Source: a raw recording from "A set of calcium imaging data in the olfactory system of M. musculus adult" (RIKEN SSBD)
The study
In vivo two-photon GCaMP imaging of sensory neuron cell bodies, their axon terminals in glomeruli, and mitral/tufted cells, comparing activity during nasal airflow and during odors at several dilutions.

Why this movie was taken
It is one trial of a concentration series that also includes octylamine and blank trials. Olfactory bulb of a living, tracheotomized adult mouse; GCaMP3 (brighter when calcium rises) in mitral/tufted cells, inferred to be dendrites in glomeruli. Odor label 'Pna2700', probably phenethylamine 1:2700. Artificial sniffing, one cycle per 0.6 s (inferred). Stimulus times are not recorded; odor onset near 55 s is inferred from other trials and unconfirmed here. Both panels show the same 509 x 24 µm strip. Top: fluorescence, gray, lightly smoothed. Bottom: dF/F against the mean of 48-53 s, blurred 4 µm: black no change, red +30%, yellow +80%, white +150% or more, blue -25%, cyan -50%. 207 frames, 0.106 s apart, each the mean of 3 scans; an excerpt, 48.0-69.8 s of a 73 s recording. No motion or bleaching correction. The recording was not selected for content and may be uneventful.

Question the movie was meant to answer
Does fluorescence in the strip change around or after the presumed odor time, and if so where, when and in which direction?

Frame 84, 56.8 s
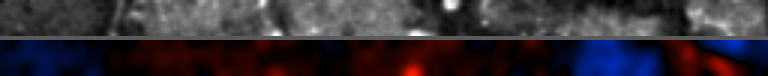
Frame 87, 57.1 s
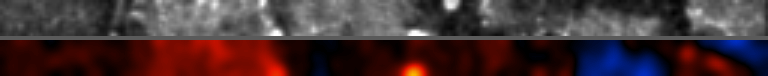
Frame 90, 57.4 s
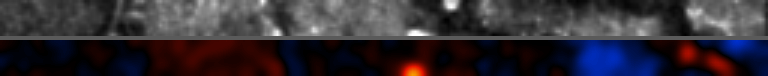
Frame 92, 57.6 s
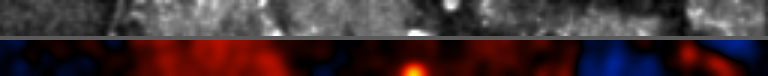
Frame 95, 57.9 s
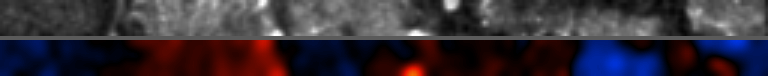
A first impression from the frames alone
Single-sniff late burst after odor-period pulses that are weaker than those reported without odor. The mitral/tufted dendrites of this glomerulus pulse once per 0.6 s sniff at about 12-20% from 56.5 s, shrink to near baseline between pulses by 60.4-61.0 s, then rise across the whole tuft to about 55% at 61.9-62.0 s and are almost back by 62.7 s, with only a weak next pulse. The notes report larger (about 40%) pulses at the same period without odor but no late burst, and a late burst with the stronger dose and with another amine. A possible reading is that odor restrains a carrier-airflow response and its removal uncovers the drive for one sniff before presynaptic inhibition or receptor adaptation shuts it down. The alternative is direct odor-off or valve-linked airflow excitation of its receptor neurons. A response larger at release than during the stimulus, and limited to one sniff, is not explained by the background.

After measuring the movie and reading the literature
One-sniff burst near the odor's end
In one glomerulus of one mouse, three of three weaker amine trials, but neither the strongest amine trial nor the single blank, showed a one-sniff burst of calcium near the presumed end of the odor, perhaps because the odor had been holding back a response that the blank also evokes.

What could not be tested comes first: there are no repeated blanks, valve or odor records, varied odor durations, sensory-terminal images or drug blocks. Cause and mechanism are therefore inferred from five single trials in one mouse.

The burst itself is seen clearly. In the main movie this glomerulus pulses at 10-19% per sniff, then reaches 54% on the sniff at 61.86 s, 12 SD above the preceding pulses, and is near baseline a second later. A similar burst occurs in 3 of 4 odor trials: 60% with Pna 1:900 and 27% with octylamine 1:2700, but essentially none with octylamine 1:100. It is absent in the one blank. Motion, saturation and repeated frames do not explain it, and the neighbouring glomerulus is flat.

The blank changes the interpretation. There the glomerulus makes small pulses until about 56.1 s, then responds at 41% and declines over eleven sniffs, ending at about 62.5 s. So the no-odor trial delivers some effective stimulus: vapour, contaminant or flow. Early pulses are smaller in 4 of 4 odor trials, and strong octylamine takes the signal below baseline. In the two phenethylamine trials the burst comes one sniff later in the trial where other odor-affected regions also recover later. The first reader's idea, that odor restrains a drive which its removal uncovers, is thus my leading account at about 50%. The blank response ending near 62.5 s may explain part of why the burst is brief; presynaptic inhibition or adaptation remains untested.

Several measurements speak against it. Phenethylamine shows no dose grading (means 9.3 and 8.8%). Near the end its pulses are close to the blank's. The strongest suppression is followed by almost no burst. The burst exceeds the blank's first pulse in 2 of 3 trials, and in Pna 1:900 the next sniff is already small. The left-end glomerulus repeats the pattern in 2 of 2 phenethylamine trials but not with octylamine 1:2700. A rebound on top of release would account for the size, and another glomerulus does overshoot in the 3 of 3 trials that suppressed it; but it also overshoots slightly in a trial that excited it. A valve transient is not excluded by one blank.

The nearest paper opened, PMC3578271, already reports glomerular OFF responses, rebound after inhibition in 4 of 7 cells, and a switch to inhibition at high dose. What is left is one further example, in mitral/tufted dendrites, tied to a blank-evoked response. The source paper could not be read. Repeated blanks and several odor durations, with valve records, would decide it.

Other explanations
1. Rebound or OFF excitation after suppression, about 22% as main cause, and compatible with release as an added part. For: burst larger than the blank's first pulse in 2 of 3; glomerulus E overshoots after odor in the 3 of 3 trials that suppressed it (18-35% versus baseline maximum about 9%). Against: almost no burst in B after its strongest suppression; E also peaks at 14.6% (baseline maximum 10%) in octylamine 1:2700, where it was excited, so overshoot does not require prior suppression.
2. Low-dose agonism as the odor thins, about 10%. For: would explain little burst at the strongest dose if clearance were slow. Against: no mirror burst as odor arrives (55.2-56.4 s), in 3 of 3 burst trials.
3. Valve-off or flow transient, about 13%. For: all bursts lie within 61.1-62.3 s, and a fixed switch sampled by sniffs can produce one-sniff steps. Against: absent in the one blank, which may not switch the same valves; the two Pna trials differ in sniff phase by only about 0.02-0.04 s, so a fixed switch would have to fall in that narrow window, unless valve timing varied.
4. Spontaneous variation or imaging artefact, about 5%. Against: z 5.7-12.4 in three trials, small shift, flat neighbour. For: no repeats exist.
Presynaptic GABA-B inhibition or receptor adaptation as the cause of the single sniff: untested.

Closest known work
Nearest, PMC3578271 (opened): in mouse bulb, 2% of 91 responding glomerular regions and 3% of juxtaglomerular cells had OFF responses, with latency following odor duration in an example; 4 of 7 odor-inhibited cells rebounded after odor; some cells switched from ON to INHIBITED at high dose. Same: glomerular excitation at odor end and suppression at higher dose. Left as new: in one mitral/tufted glomerulus, the late burst goes with a response also present in a blank, and is confined to about one sniff.
PMC6397952 (opened in part): mitral/tufted cells that respond to a sniff-to-sniff fall in odor; awake spike recording, two-fold steps, no suppressed blank response.
PMC7335155 (opened in part): widespread odor antagonism at sensory neurons and glomeruli; mixtures, no offset burst in the passages read.
PMC8059884 (opened in part): mitral/tufted suppression nearly always accompanied by reduced glutamate input.
PMC5719977 and PMC5890244, opened in part: nothing matching in the passages read.

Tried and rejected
Motion, repeated frames, saturation and global brightness change do not explain the burst. Raw map correlations (0.84-0.88) were partly resting brightness (about 0.77); after removing it they are 0.61-0.69.
Projection, averaging and excerpting: each frame averages 3 scans (0.106 s), which can blunt a peak but cannot create a 0.6 s burst. The strip is one optical plane, so depth is unsampled. The excerpt omits 0-48 s, so earlier spontaneous bursts of this size cannot be excluded. The baseline choice sets absolute dF/F but not the within-trial jump. Colour decoding is approximate at the orange end; the gray panel gives the same ratios.
Withdrawn from my first version: that the glomerulus is silent before 56.1 s in the blank (it has small sniff pulses), and that B's late onset in odor trials is good evidence for a shared drive. In Pna 1:2700 the odor-excited spot reaches half at 56.25 s, only about 0.3 s before B's first pulse. A sixth trial could not be opened.

